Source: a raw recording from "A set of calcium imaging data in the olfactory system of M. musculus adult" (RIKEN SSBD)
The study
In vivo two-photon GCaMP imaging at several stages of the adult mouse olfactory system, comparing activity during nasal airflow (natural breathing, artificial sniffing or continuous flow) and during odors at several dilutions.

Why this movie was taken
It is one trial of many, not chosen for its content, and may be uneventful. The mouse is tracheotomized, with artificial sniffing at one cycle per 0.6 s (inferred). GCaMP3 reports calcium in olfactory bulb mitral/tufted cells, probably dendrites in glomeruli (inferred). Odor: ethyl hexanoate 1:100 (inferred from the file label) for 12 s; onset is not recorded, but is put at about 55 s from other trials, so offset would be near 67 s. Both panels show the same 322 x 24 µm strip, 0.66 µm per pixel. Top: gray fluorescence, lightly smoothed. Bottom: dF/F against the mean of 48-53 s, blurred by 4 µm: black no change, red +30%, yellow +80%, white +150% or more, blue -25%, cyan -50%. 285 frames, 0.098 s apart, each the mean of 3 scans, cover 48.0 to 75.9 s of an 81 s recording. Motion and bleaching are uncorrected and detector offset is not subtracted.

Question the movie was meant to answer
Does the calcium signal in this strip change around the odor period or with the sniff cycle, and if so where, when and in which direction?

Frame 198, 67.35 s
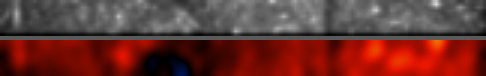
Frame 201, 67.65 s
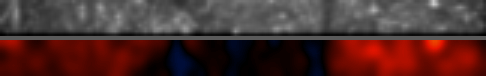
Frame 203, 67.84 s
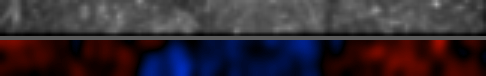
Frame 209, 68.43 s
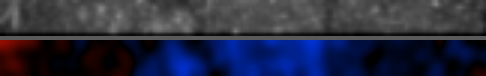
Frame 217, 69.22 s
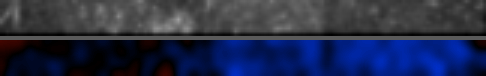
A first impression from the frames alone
Long undershoot after odor, in order of loss of excitation and with the border less affected. Seen: the probable glomerulus drops below its pre-odor level from about 67.8 s and the far zone from about 68.5 s. The far zone stays near -9 to -17% to the end, while the first partly recovers. In several frames (69.22, 70.30, 71.09, 75.90 s) the narrow gap is nearer baseline than either flank, and the weaker neuropil stays near zero, so uniform bleaching is unlikely. Possible neural causes: adapted or presynaptically inhibited axons withdrawing airflow-driven input, or after-hyperpolarization. A rival not raised in the notes is functional hyperemia: odor activity dilates glomerular vessels over seconds, which can absorb light and displace tissue, matching both the dimming and the lost contrast of puncta.

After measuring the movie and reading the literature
Smell-responsive areas dim after the odor ends
In all four trials of one strip of mouse olfactory bulb, the two areas most excited by a 12-second odor became dimmer than before it for at least 8 seconds, and their signal in time with each artificial sniff usually shrank too, for a reason not yet tested.

No blank trial, airflow-off period, sensory-axon recording, blocker or reference dye was available, so the cause of this effect is untested. What is seen is a post-odor undershoot in 4 of 4 trials, all from one strip.

The glomerulus ends 12-20% and the far zone 14-30% below baseline in linearised gray; the colour panel gives smaller numbers. The map repeats with correlations of 0.81-0.95. The glomerulus crosses baseline first in 4 of 4, though by one frame in one trial. Recovery varies between trials. The border is less reduced than its flanks in 4 of 4, but is too thin to be a strong control.

Odor excitation alone does not set the undershoot. The weak neuropil, as bright as the far zone and excited 42-51% by odor, falls less than both zones in 4 of 4. It also has little sniff-locked signal before odor. In held-out trials, odor response and prior sniff modulation together predict the map at r 0.89-0.96; their product does no better. Most of this reflects a few large zones, and within the left part the odor relation reverses in 3 of 4 trials.

Sniff-locked signal relative to local brightness falls in the far zone in 4 of 4 trials and in the glomerulus in 3 of 4. In the main movie's glomerulus the fall is not distinguishable from zero. The bright triangle also loses 21-27% in 4 of 4, so a strip-wide change, perhaps in airflow, may contribute. Purely multiplicative dimming by blood would need different constant offsets in the two zones, and larger than the darkest pixel; this argues against it, but the offset is not known and mixed causes remain.

Could the display have produced it? Smoothing and three-scan averaging cannot create an 8-second fall in selected zones, but blur mixes gap and flanks. Gamma and black level alter its size and can alter modulation fractions. The 48-53 s baseline sets zero, and the excerpt hides the last 5 s. Motion and bleaching are uncorrected in the source; registration did not change the result.

My reading, at 50%, is partial withdrawal of sniff-driven input after odor. Sensory adaptation is the likely means, by inference. Nearest is PMC4585128, where prolonged odor reduces later glomerular responses through peripheral adaptation. What may remain new is the lowered resting and sniff-locked signal after odor, in one strip. Blank trials come first. Then airflow-off and axon recordings: withdrawn input predicts the same undershoot in axons and none below the no-airflow level.

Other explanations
1. Postsynaptic suppression or after-hyperpolarization (20%). For: deepest in odor-excited zones; would reduce tonic floor and modulation. Against: odor-excited weak neuropil undershoots least, though it may hold different cells. Not separable here.

2. Changed airflow or delivery after odor (12%). For: triangle modulation also falls 21-27% in 4 of 4. Against: fractional loss over columns correlates with odor response (r 0.74, 24 columns, four-trial average); the 0.6 s rhythm continues. Blank trials would decide.

3. Functional hyperemia, absorption or tissue displacement (12% as main cause). For: seconds-long and local; lateral shifts up to about 2 px (1.4 µm) after odor. Against: pure multiplicative dimming needs a constant pedestal of 11.7-14.6 in the far zone but 18.7-23.6 in the glomerulus, so no single pedestal fits, and the darkest time-mean pixel is 7.6-9.0. That bound is imperfect: the darkest pixels may be edge-affected, and the first percentile is 13.5-13.8, close to the far-zone requirement. Hyperemia plus a separate loss of modulation is not excluded. Gap half-width did not grow (12 to 12, 13 to 10, 11 to 9, 12 to 12 px), which tests one thin gap, not capillaries.

4. Focus drift or motion (4%). Main far-zone image correlation falls to 0.77-0.91, left part 0.96-0.98. Lateral registration changes both zones by 0.3 points or less. Axial motion untested.

5. Bleaching (2%). Spared regions and partial recovery oppose it. Far-zone starting brightness is highest in trial 1 (25.2) and 21.0-22.9 later, so slow loss or lasting adaptation across trials is possible.

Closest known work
Nearest opened: PMC4585128 (passages read). 30 s odor reduces later M/T glomerular responses to about 70% at 1 min, recovering by 6 min, attributed mainly to peripheral adaptation. Same: M/T glomeruli weakened after prolonged odor. Left as possibly new: resting fluorescence below baseline, and reduced sniff-locked signal without odor, mapped in one strip.

PMC8059884 (passages read): suppressive MT calcium responses nearly always come with reduced glutamate, with OSN adaptation as one possible cause. Same candidate mechanism; in passages read, suppression is odor-evoked.

PMC13116878 (passages read): basal glomerular activity depends partly on nasal airflow. Its odor-off maps are 10-14 min after a long exposure.

PMC6597857 (passages read): clean-air inhalation-linked suppression in some M/T cells; different time scale.

PMC5719977 (passages read): mitral cells adapt to continuous odor; no post-odor undershoot in passages.

PMC3578271 (passages read): OFF and inhibited juxtaglomerular cells.

PMC8474650 (passages read): bulbar contribution to odor adaptation (abstract).

PMC3610170, PMC4219419, PMC8127944 (passages read): no match seen. PMC8275716: opened, no keyword match. PMC4463813, mitral AHP: abstract only.

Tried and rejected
- Bleaching alone: opposed by spared regions and partial recovery.
- In-plane motion: registered far zone -20.5% vs raw -20.4% in main. Sniff-locked lateral motion estimates rise after odor (0.03-0.10 to 0.13-0.41 px) while modulation falls; they do not test axial motion.
- Shared-baseline bias: predictors from other trials keep r -0.77 to -0.84.
- Baseline brightness: weak predictor (r -0.14 to -0.44).
- Multiplication of odor and sniff terms: not better than addition; withdrawn.
- 'A ratio to the mean excludes hyperemia': too strong given an unknown pedestal; replaced by the pedestal test.
- Gap as control: too narrow and dark.
- A check failed on a coding error; rerun as a check. Search quota ended at a check.

